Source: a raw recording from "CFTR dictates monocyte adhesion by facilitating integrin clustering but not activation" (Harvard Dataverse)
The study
The authors ask how CFTR, the channel mutated in cystic fibrosis, bears on monocyte adhesion and on the integrins involved. Flow-chamber recordings were made on three days, with or without the chemokine CCL2 and with 0, 10 or 50 µM CFTR inhibitor.

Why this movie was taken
It is one field of the no-CCL2, 50 µM inhibitor condition, to be compared with the other conditions. Absence of CCL2 is inferred from the folder label; inhibitor compound and timing are not recorded. Monocyte source is not recorded for this assay (human blood monocytes elsewhere in the study). The paper describes a chamber coated with P-selectin and ICAM-1. Shear stress, flow direction in this file and time since perfusion began are unknown; most recordings of the study flow right to left. 'Rolling' names the assay, not each cell's behaviour. Images are transmitted light with DIC-like relief; integrins are not labelled. Dark bands at top or bottom appear to be channel walls. Single panel, 512 x 512 px, about 0.97 µm per pixel (inferred). Every third raw frame is shown: 200 frames, 0.3 s apart, 0 to 59.7 s, without registration or shading correction. Overall brightness changes, probably from the illumination. Cell density differs between fields.

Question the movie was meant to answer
How do monocytes treated with 50 µM CFTR inhibitor, without CCL2, behave on the coated surface over one minute?

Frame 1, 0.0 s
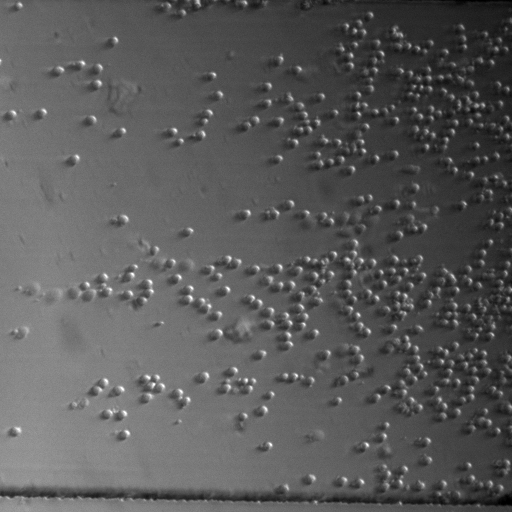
The monocytes here face a minimal mimic of inflamed endothelium: a wall said to carry P-selectin and ICAM-1, with perfusion past it. In other work, P-selectin catches passing leukocytes through PSGL-1, and its fast-breaking bonds let them roll. ICAM-1 holds them through β2 integrins such as LFA-1 and Mac-1, and VLA-4 would need a different ligand, usually VCAM-1. Chemokines such as CCL2 normally push integrins toward high affinity and turn rolling into arrest. Without CCL2, this field asks what selectin capture and basal integrin activity achieve when CFTR is inhibited; any effect of the drug needs the comparison fields.

The surface is already heavily populated, with several hundred cells roughly 10 µm wide lying in sharp focus near the wall. Most are round and high-relief, so few have progressed to spreading. A handful of broad, faint bodies could be monocytes that have already flattened, or cells out of the focal plane. Cells crowd toward one end and thin out toward the other, often in chains and clusters. That could reflect capture near the inlet and cells nucleating further capture downstream, or uneven coating or loading. Small bodies beside some cells may be platelets or fragments. One frame cannot separate rolling from firm arrest.

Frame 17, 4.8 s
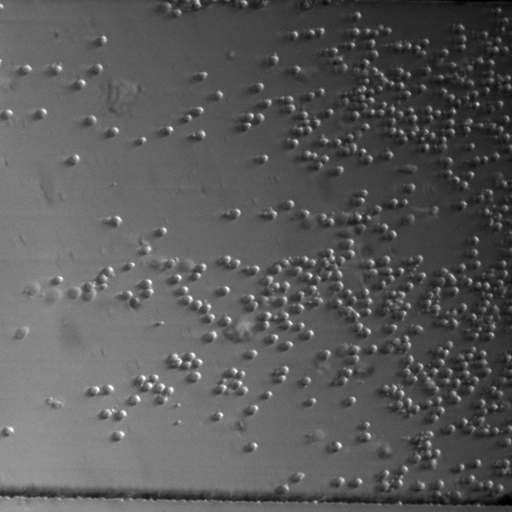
Flow is carrying cells away from the crowded end, which must therefore be upstream, and many monocytes are rolling. In the sparse region, moving single cells advance mostly 4–25 µm in 4.8 s, about 1–5 µm/s, far too slowly for free cells, while neighbours a few diameters away stay put, as do marks on the wall. This mixture fits bonds repeatedly forming at each cell's front and breaking at its rear, probably P-selectin–PSGL-1, with stationary cells held by more bonds or by basally active β2 integrin on ICAM-1. Five seconds cannot distinguish true arrest from a pause.

Clusters travel faster: one near the lower wall enters from upstream and covers roughly 70 µm in 4 s, and a compact group of about five overtakes slower cells in uneven steps. Grouped cells probably catch more drag per wall bond. The moving cells remain round. Several broad, faint cells have not moved, so they are attached rather than suspended in the stream, either flattened on this wall or held on another surface.

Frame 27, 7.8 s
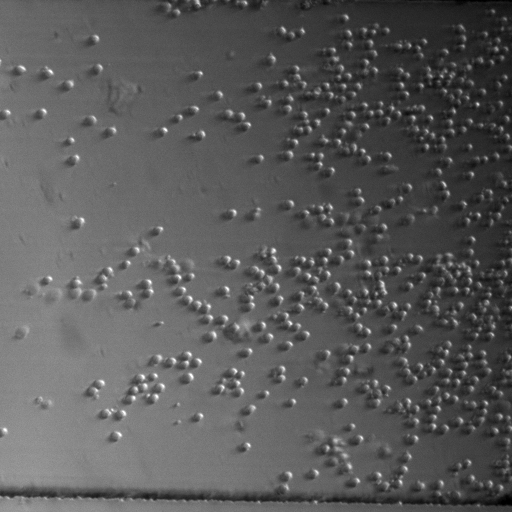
Rolling here is stop-and-go. In the sparse region, one monocyte with a small attached body barely moves from 4.8 to 6.3 s, jumps about 25 µm downstream within roughly 0.6 s, then slows sharply. That fits the last few wall bonds breaking and new ones, probably P-selectin–PSGL-1, catching the cell again, so a pause of a few seconds need not be arrest. Many others still creep at 2–4 µm/s, while some single cells have held position, making basal β2-integrin binding to ICAM-1 possible but unproven.

Clusters are mobile and keep rearranging. Near the lower wall, one moves about 80 µm in 3 s, changing outline and running into attached single cells on its way, while farther upstream a group of about six breaks from a larger aggregate, shifts and stops again. Cell–cell contacts seem to hold while wall bonds fail, consistent with high drag per bond; their molecules are unknown. Cells remain round, with no visible spreading.

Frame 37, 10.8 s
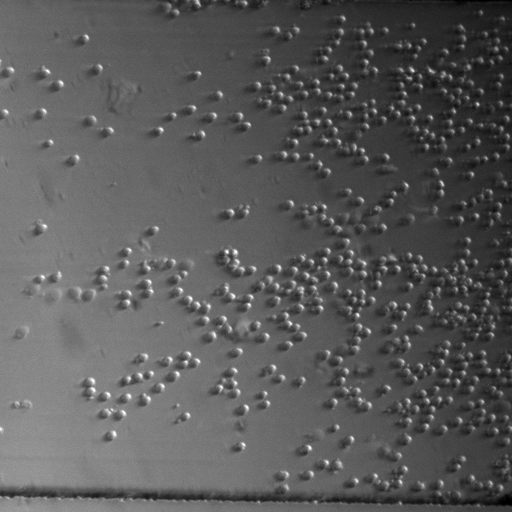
Each monocyte keeps switching between holding and slipping, probably as its few selectin bonds break and reform. In the sparse region, one cell carrying a small attached body hardly advances until about 9.3 s, then covers roughly 30 µm in the next 1.5 s, near 20 µm/s. Nearby singles creep at about 3 µm/s, and several have not shifted in these 3 s. Such holding could rest on basal β2-integrin binding to ICAM-1 or on more selectin bonds.

Clusters are less durable than I suggested. The heap near the lower wall opens into a loose row within about 0.6 s, and most of that row then blurs and vanishes between 9.3 and 9.9 s, leaving separate cells and a pair. Its members were probably released back into the stream, so capture here is reversible even for cells that had settled. Farther along, a loose group spreads out as some members roll ahead of held ones. In midfield, however, a cluster moves about 35 µm downstream and gathers around an attached pair, suggesting that held cells act as obstacles or as secondary capture sites. I see no spreading.

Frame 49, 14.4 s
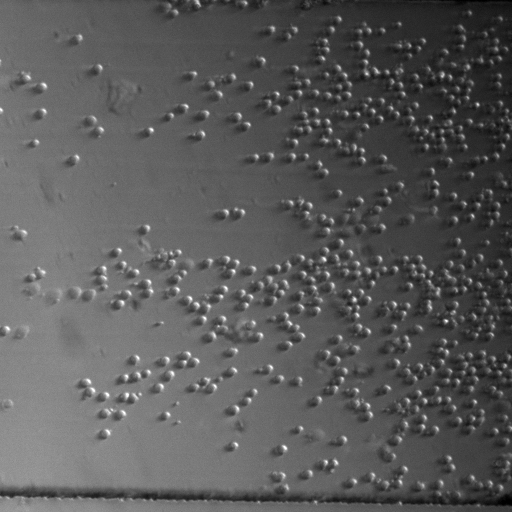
Rolling and holding still coexist here, and groups keep breaking up where some members grip the wall better than others. In the sparse region, several monocytes have not moved in 3.6 s, while neighbours roll at about 2–5 µm/s. Basal β2-integrin binding to ICAM-1, or simply more selectin bonds, could account for the held cells.

Between midfield and the lower wall, a small group stays put until about 12.0 s, then slips roughly 20 µm and is caught again, leaving one member behind. Wall bonds probably failed almost together in the moving cells, and the load then overcame their contact with the held one.

The midfield cluster that had gathered around an attached pair opens by 11.4 s, but by 12.0 s some of its cells have condensed again into a clump about 50 µm downstream, which then only creeps to 14.4 s. Holding at the pair was therefore brief, and the wall soon caught the escaping cells again. Farther across, a few cells arrive beside a monocyte that has kept its place, which fits another temporary obstacle, though chance proximity is possible. Cells stay round, though one held single looks slightly softer, too little yet to call spreading.

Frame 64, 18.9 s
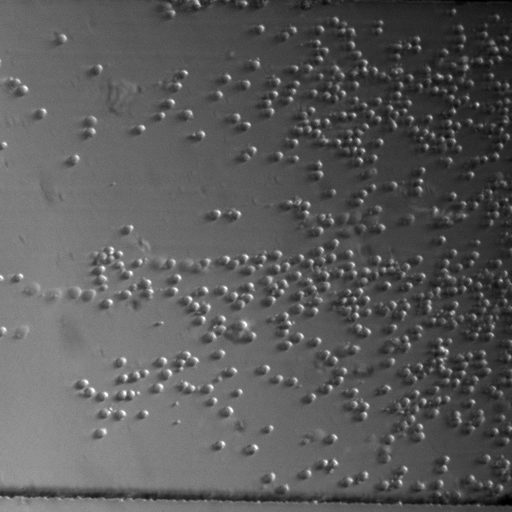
The midfield cluster shows a new round of slip and recapture. The clump that had been creeping lets go, briefly blurs as it probably tumbles, and travels roughly 55 µm by 16.8 s, about 20 µm/s, then stops beside two monocytes that have kept their place. They are still there at 18.9 s. Neighbour contacts may brake the group, or several members may have regained P-selectin bonds at once; the stop alone cannot separate these.

A similar event follows in the upper crowded region. After about 16.8 s a loose group appears to cross a bare gap at around 30 µm/s, then slows as it packs against a row already on the wall. Such transfers help keep the population patchy.

In the sparse region, several singles hold for all 4.5 s while others roll at about 2–4 µm/s, one coming to lie beside a held cell. That held cell is no longer as round as at 0.0 s: in the same place, it has lost about a fifth of its relief and looks broader, while a held neighbour is unchanged. It is probably starting to spread, which would need more than a few fast-breaking selectin bonds.

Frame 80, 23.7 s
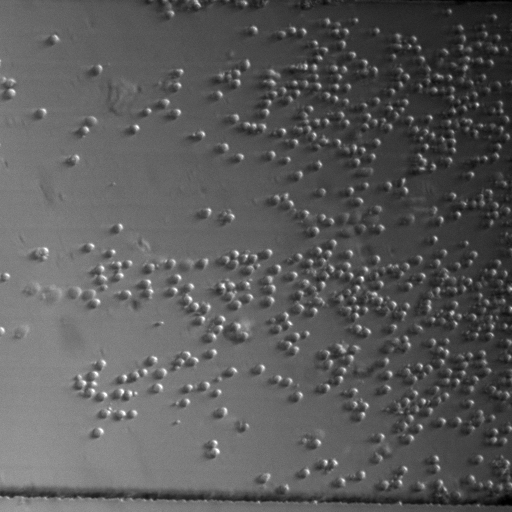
The midfield stop at the held pair proves to be only a pause. Until about 21.3 s the group stays bunched; its members then string out downstream, and by 23.7 s a cell or tight clump with small attached bodies lies well ahead, after an apparent dash of roughly 35 µm in the last second. Others lag, which suggests their wall bonds fail at different times.

The upper crowded group does the same: it bunches and moves at about 20 µm/s between 21.3 and 22.2 s, then stretches into a short row beside a monocyte already on the wall.

An aggregate is caught over midfield only briefly. It is sharp among residents from 19.5 to 20.1 s, slides roughly 40 µm, and is gone by 20.4 s, when a motion streak crosses the bare wall downstream. A few bonds probably slowed it without holding it, and its exit underlines how strongly wall bonds brake the rollers.

In the sparse region several singles still hold while others creep at about 1–3 µm/s. Most remain round, so their holding fits either basal β2-integrin binding or clustered selectin bonds. The flattening single stays in place and keeps losing relief.

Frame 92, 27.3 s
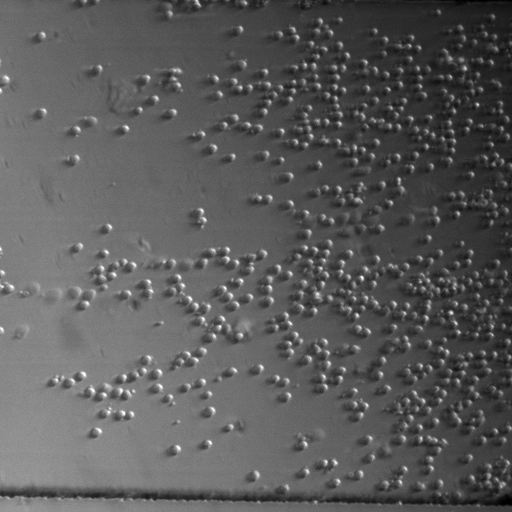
The crowded region gains new cells as whole aggregates, not just by recycling those already on the wall. Between 24.9 and 25.5 s a compact group of several monocytes appears beside a sparse row, brakes to roughly 9 µm/s, then slips about 25 µm in the last 0.6 s and loosens among the row's held members. A denser heap settles nearby by 26.1 s and has scarcely shifted since. Neither was visible in focus just upstream, so each was probably caught from faster flow. Unlike the aggregate lost at 20.4 s, these stayed.

At the downstream end, capture fails. The midfield clump that dashed ahead catches the single in front by about 25.5 s, but both slide away after 26.1 s and have all but left the field by 27.3 s. Beside them another aggregate lands on a broad, faint cell at 25.5 s and slides off it by 26.7 s, while that cell does not shift. Near the lower wall a pair separates: one monocyte rolls about 36 µm, its partner only 6 µm, so adhesion differs even between neighbours.

In the sparse region others roll at 2–4 µm/s and several still hold. One held single has now lost about 30% of its relief while a held neighbour is unchanged, which fits flattening better than lost focus.

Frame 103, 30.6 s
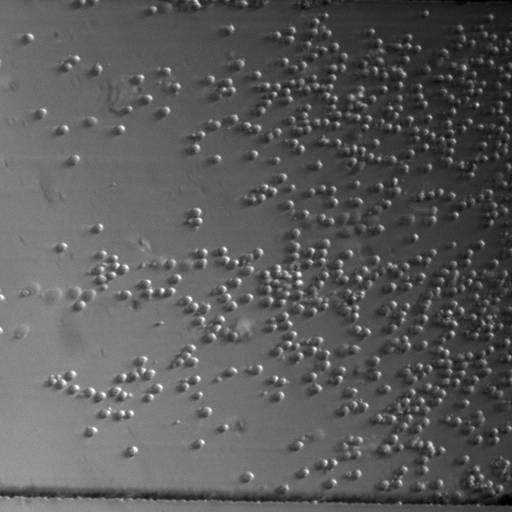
Group slip and recapture now dominates the traffic, with monocytes that hold the wall acting as temporary collecting points. In midfield, monocytes from a loose heap roll downstream and pack against a short column of slower cells, so a dense patch of about fifteen exists by 30.6 s. Just upstream, a separate clump with small attached bodies slides roughly 65 µm and stops among residents. Crowding may shelter cells from flow or add cell–cell braking; neither is resolved here.

Near the lower wall a large aggregate slides in from upstream at about 28.2 s, covers roughly 50 µm by 28.8 s and brakes where residents are dense. It loosens, and about six cells slide on at roughly 20–30 µm/s.

In the sparse region, a pair probably released from the upper small group reaches a held cell, then slips past it. One single rolls about 40 µm, fairly steadily at 12 µm/s, while another nearby moves only 4 µm and several hold. Monocytes thus differ widely in bond number or strength. Most remain round; the one held single that was losing relief stays put and looks broad and low.

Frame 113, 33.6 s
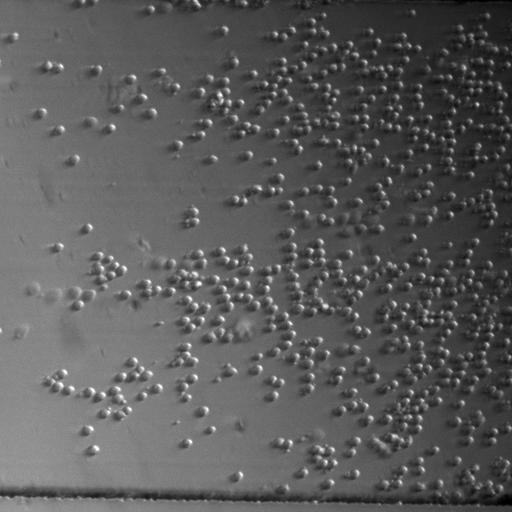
Whole aggregates now roll past, and perhaps partly over, residents that keep their own wall bonds. Much of the dense midfield patch I called a gathering at 30.6 s proves to be a passing aggregate: a compact, overlapping clump works free and travels roughly 90 µm downstream, about 30 µm/s, leaving the slower column behind. A second clump in the upper crowded region hesitates until about 32.1 s, then surges and brakes beside slower cells, covering about 130 µm in all. It blurs at 33.0 s, so it may be tumbling, with only some members touching the wall. That would explain the speed: the drag of many cells falls on few bonds, probably P-selectin–PSGL-1.

Elsewhere a small midfield group stretches into a string as its leaders outrun its rear. In the sparse region the 12 µm/s roller keeps that pace while several singles hold, so differences in adhesion persist for seconds. Most cells remain round, but one holder has by now lost about a third of its initial relief without moving, so holding can lead to flattening here.

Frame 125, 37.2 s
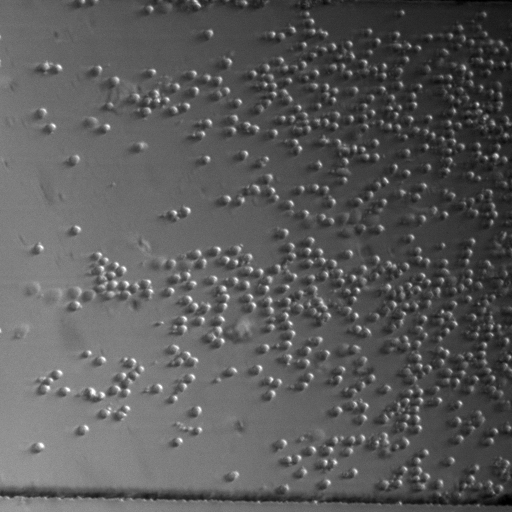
Held monocytes are again taking up moving aggregates, which lose their compact form on arrival. The upper clump travels about 40 µm from 33.6 to 34.8 s, pauses, slips about 20 µm more, then almost stops by 36.0 s and loosens among slow singles. These steps suggest it drops to the wall and regains bonds, probably P-selectin–PSGL-1, on several members.

In midfield, the aggregate that had broken free slides roughly 60 µm and fills the gap between two sets of residents that barely shift. Contact with residents and new wall bonds could each brake it.

Unequal adhesion shows within a pair nearby: after holding across the flow, its lower member swings round and ahead by 37.2 s, moving about 20 µm against its partner's 7 µm, so the partner acts as an anchor. Near the lower wall, one single holds briefly, then rolls at about 17 µm/s while its neighbour scarcely moves.

Several other singles stay put. One is now broad and low, and a second has lost about a fifth of its relief. Such flattening in place favours firm, probably β2-integrin contact with ICAM-1 in these two; for round holders, selectin holding and arrest remain unresolved.

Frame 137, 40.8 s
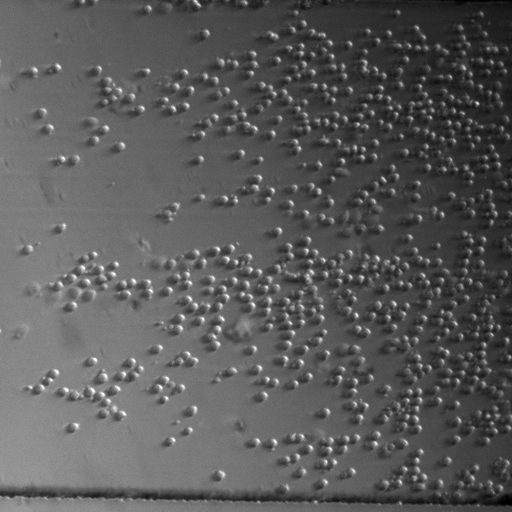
Aggregates are still braking and opening as they roll through monocytes that grip the wall better. In the crowded midfield band, an overlapping clump becomes distinct at about 38.4 s. It slides roughly 75–85 µm by 40.8 s, slowing from about 40 to 20 µm/s as it loosens among slower residents. As it settles, more members can probably form P-selectin–PSGL-1 bonds, though collisions with residents could also brake it.

The midfield aggregate that had filled the gap fans out downstream. Its leaders advance about 40 µm while several monocytes at its rear barely shift. Some leaders overlap broad, faint cells without displacing them, so those cells are firmly attached, probably flattened.

Single cells are also lost and caught in the sparse region. At 39.0 s one of two neighbours vanishes, leaving a motion streak, and by 39.3 s a new cell lies about 160 µm downstream against a held monocyte. If it is the same cell, it flew at over 250 µm/s and stopped within one frame. A second cell is caught beside a roller at the same moment. The small upper group moves roughly 40 µm, mostly before 39.0 s.

Several singles still hold; two of them are flattening in place.

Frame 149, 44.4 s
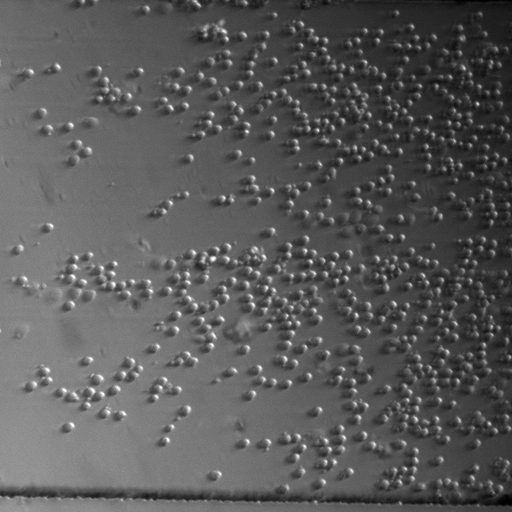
Aggregates are still arriving from faster flow and braking against resident monocytes. In the upper crowded region, one of roughly ten cells appears at about 41.4–42.0 s, slows at once to around 10 µm/s and loosens. Nearer the upper wall another streaks in from upstream at 43.2–43.5 s, crosses roughly 190 µm in 0.3 s, then brakes so hard that it moves only about 28 µm in the next 0.6 s. By 44.4 s it has run up to a slow single, but it had slowed before touching it, so wall bonds probably did most of the braking.

In midfield, two tight clumps with small bodies slide roughly 55 and 75 µm through held monocytes from 41.4 s, at about 20–25 µm/s, then slow. They stay compact and overlap residents, so probably only a few members reach the P-selectin wall.

In the sparse region several singles still hold while neighbours roll. One broad, elongated, low-relief cell is the same monocyte that was round and sharp at 0.0 s. It has kept its place since, so it has probably spread. That fits β2 integrin on ICAM-1, without naming the bond. Most other monocytes remain round.

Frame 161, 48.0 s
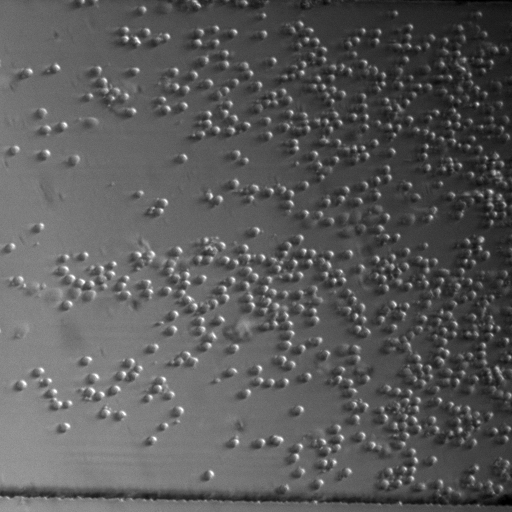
Capture by the wall remains local and reversible: neighbouring monocytes let go at different moments. In the sparse region, one member of a trio keeps its place while the other two slip about 40 and 60 µm, mostly before 46.8 s. The one that stays is a held cell that has lost about a third of its relief, so the flattening cell grips better than its round neighbours. In a nearby string, the rear cell catches up, pauses about 1 s against partners that barely move, then dashes roughly 20 µm past them.

A row of several monocytes leaves the upper group and crosses the sparse region, covering about 70 µm in 0.3 s as it passes a held single that does not shift. It brakes beside a pair for about 1 s and is gone by 47.7 s, while the pair stays. Near the upper wall, a clump surges onward at around 50 µm/s, brakes by 46.2 s and opens into about seven monocytes. The two compact midfield clumps alternate holds and slips of tens of micrometres. Another aggregate crosses over residents at 45.3–45.6 s, apparently uncaptured.

Other singles still hold and look round, leaving β2-integrin arrest unproven for them.

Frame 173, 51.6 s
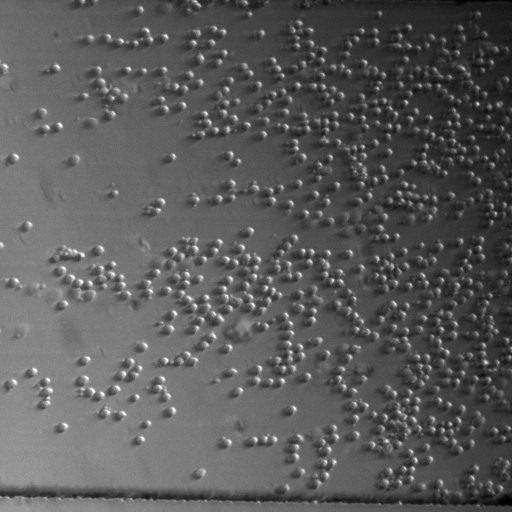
Capture and escape still alternate, and aggregates now show how rolling depends on sharing wall contact. In the upstream midfield, one aggregate draws into a compact heap after 48.6 s, blurs briefly at 50.4 s as it probably tumbles, then opens into separate monocytes by 51.6 s, having moved about 60 µm (roughly 20 µm/s). Just above it, a second advances about 90 µm, pausing near 50.1 s before surging and slowing into a short column across the flow. Settling probably lets more members form P-selectin–PSGL-1 bonds.

One of the two compact midfield clumps breaks ahead, slides about 70 µm and slows beside residents that scarcely move; the other creeps about 20 µm, so similar clumps do not share fate. Near the upper wall, the group that had opened strings into a row: leaders roll about 35 µm while a rear cell holds.

In the sparse region, singles roll at 3–9 µm/s, yet several stay fixed. Two of these have flattened in place, one to little more than half its first relief, which points to firm arrest. The round holders could rest on selectin bonds or basal β2 integrin.

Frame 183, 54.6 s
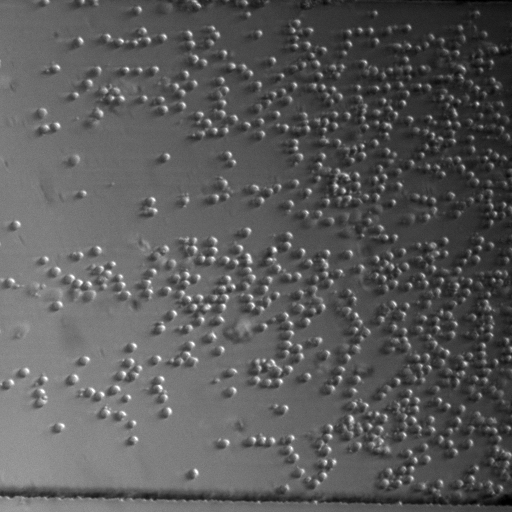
Monocyte groups are still slipping and being recaptured where residents hold. The upstream midfield aggregate that had opened by 51.6 s lets go again. Most of it travels roughly 60 µm, largely before 53.1 s, then nearly stops as a dense heap among slower monocytes, leaving a short row behind. Near the lower wall, a crowded heap shifts about 45 µm and stretches, so its members grip unequally.

Beside the midfield column, a small clump barely moves until 54.0 s, then slips about 15 µm in 0.6 s and packs against a resident row. Such a delayed release fits failure of a few P-selectin–PSGL-1 bonds. Of the two compact midfield clumps, the rear one now holds; the front one has come apart, part of it probably carried off, as a motion streak at 52.2 s suggests.

In the sparse region, one monocyte rolls about 30 µm past a small fixed mark on the wall, while several singles hold. Two holders are now clearly flattened, and a third has lost about a fifth of its relief, while a nearby holder has not changed. Spreading thus proceeds cell by cell, without added chemokine.

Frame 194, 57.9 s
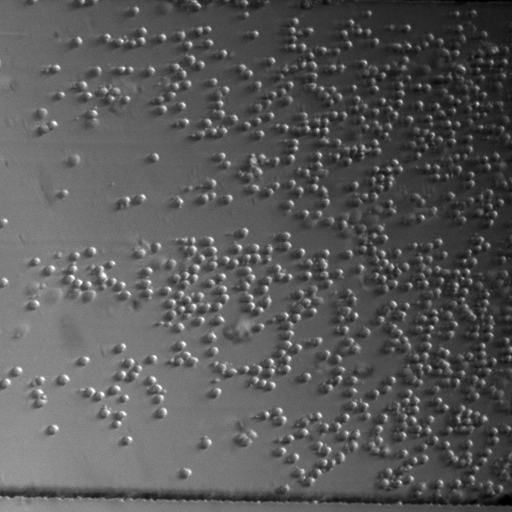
The monocytes keep sharing, losing and regaining wall contact as the minute nears its end. The dense midfield heap I described as nearly stopped was only pausing. It runs into slower monocytes by 55.8 s and overlaps them. A compact clump of about ten then emerges on the downstream side, dashes roughly 30 µm between 56.7 and 57.3 s, and slows and loosens by 57.9 s, leaving other cells behind. That fits a few P-selectin–PSGL-1 bonds failing under the whole clump's drag, then more members touching the wall.

In the lower midfield, another group stretches into a curved string: its leading cells advance about 40 µm while neighbouring residents barely shift.

In the sparse region, a pair stays put until about 55.8 s, then swings along the flow, one member moving about 25 µm and the other 11 µm. Singles roll at 3–7 µm/s past several that hold. Most cells remain round, but three holders have lost a third or more of their first relief in place. β2-integrin arrest is the likely reason for these, though not shown, and any CFTR effect needs the comparison fields.

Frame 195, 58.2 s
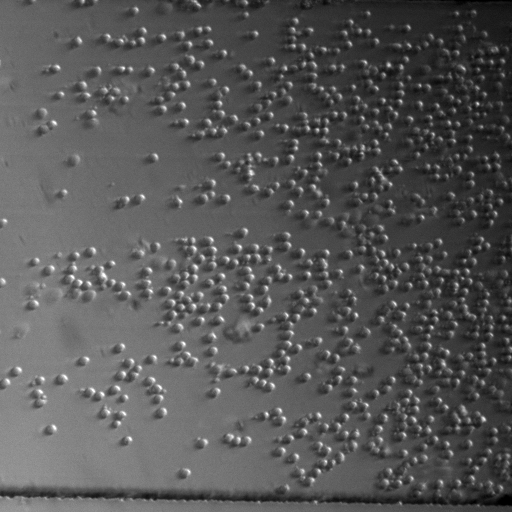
Almost every monocyte keeps its wall contacts over this 0.3 s, so the visible change is confined to a few groups whose members share bonds unequally. Near the lower wall, a blurred, overlapping clump opens into a row of three sharp, round monocytes along the flow, its front moving roughly 10–15 µm. The row suggests that the cells have settled onto the surface, where each can probably form its own P-selectin–PSGL-1 bonds; a single just downstream rolls about 4 µm.

In the upper midfield, a loose clump does the opposite, drawing into a short column across the flow just behind slower monocytes, and another group upstream of it also compacts. Cells behind probably slip before those ahead, so groups bunch before they can spread again. The leading members of the lower-midfield string slide several micrometres while the cells behind barely shift.

Most singles move too little here to separate slow rolling from holding, and the few flattened ones keep their places.

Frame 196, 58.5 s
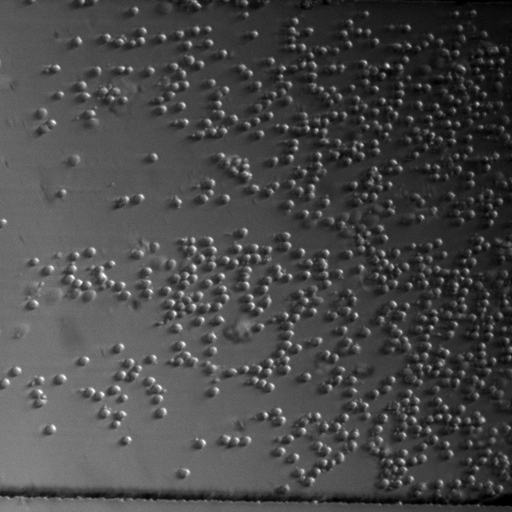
Monocyte groups are still releasing and being caught within fractions of a second, while most cells barely shift. In the upper midfield, the short column that had drawn up across the flow slips roughly 10 µm and packs against the slower monocytes just downstream, which stay put. This extends the bunching seen at 58.2 s: trailing cells probably lose P-selectin–PSGL-1 bonds first and pile onto better-held ones.

Farther upstream, in the lower crowded region, a compact clump opens into an uneven row along the flow, its leading members advancing some 10–20 µm ahead of its rear. Nearer the lower wall, a tight heap of about eight to ten cells appears where a looser group lay. A motion-blurred body lay about 50 µm upstream at 58.2 s and is now gone, so an aggregate from faster flow was probably caught there within 0.3 s.

The row of three now holds except for its leader, which advances about 3 µm, supporting separate wall contacts. Most monocytes remain round, and the flattened holders do not move.

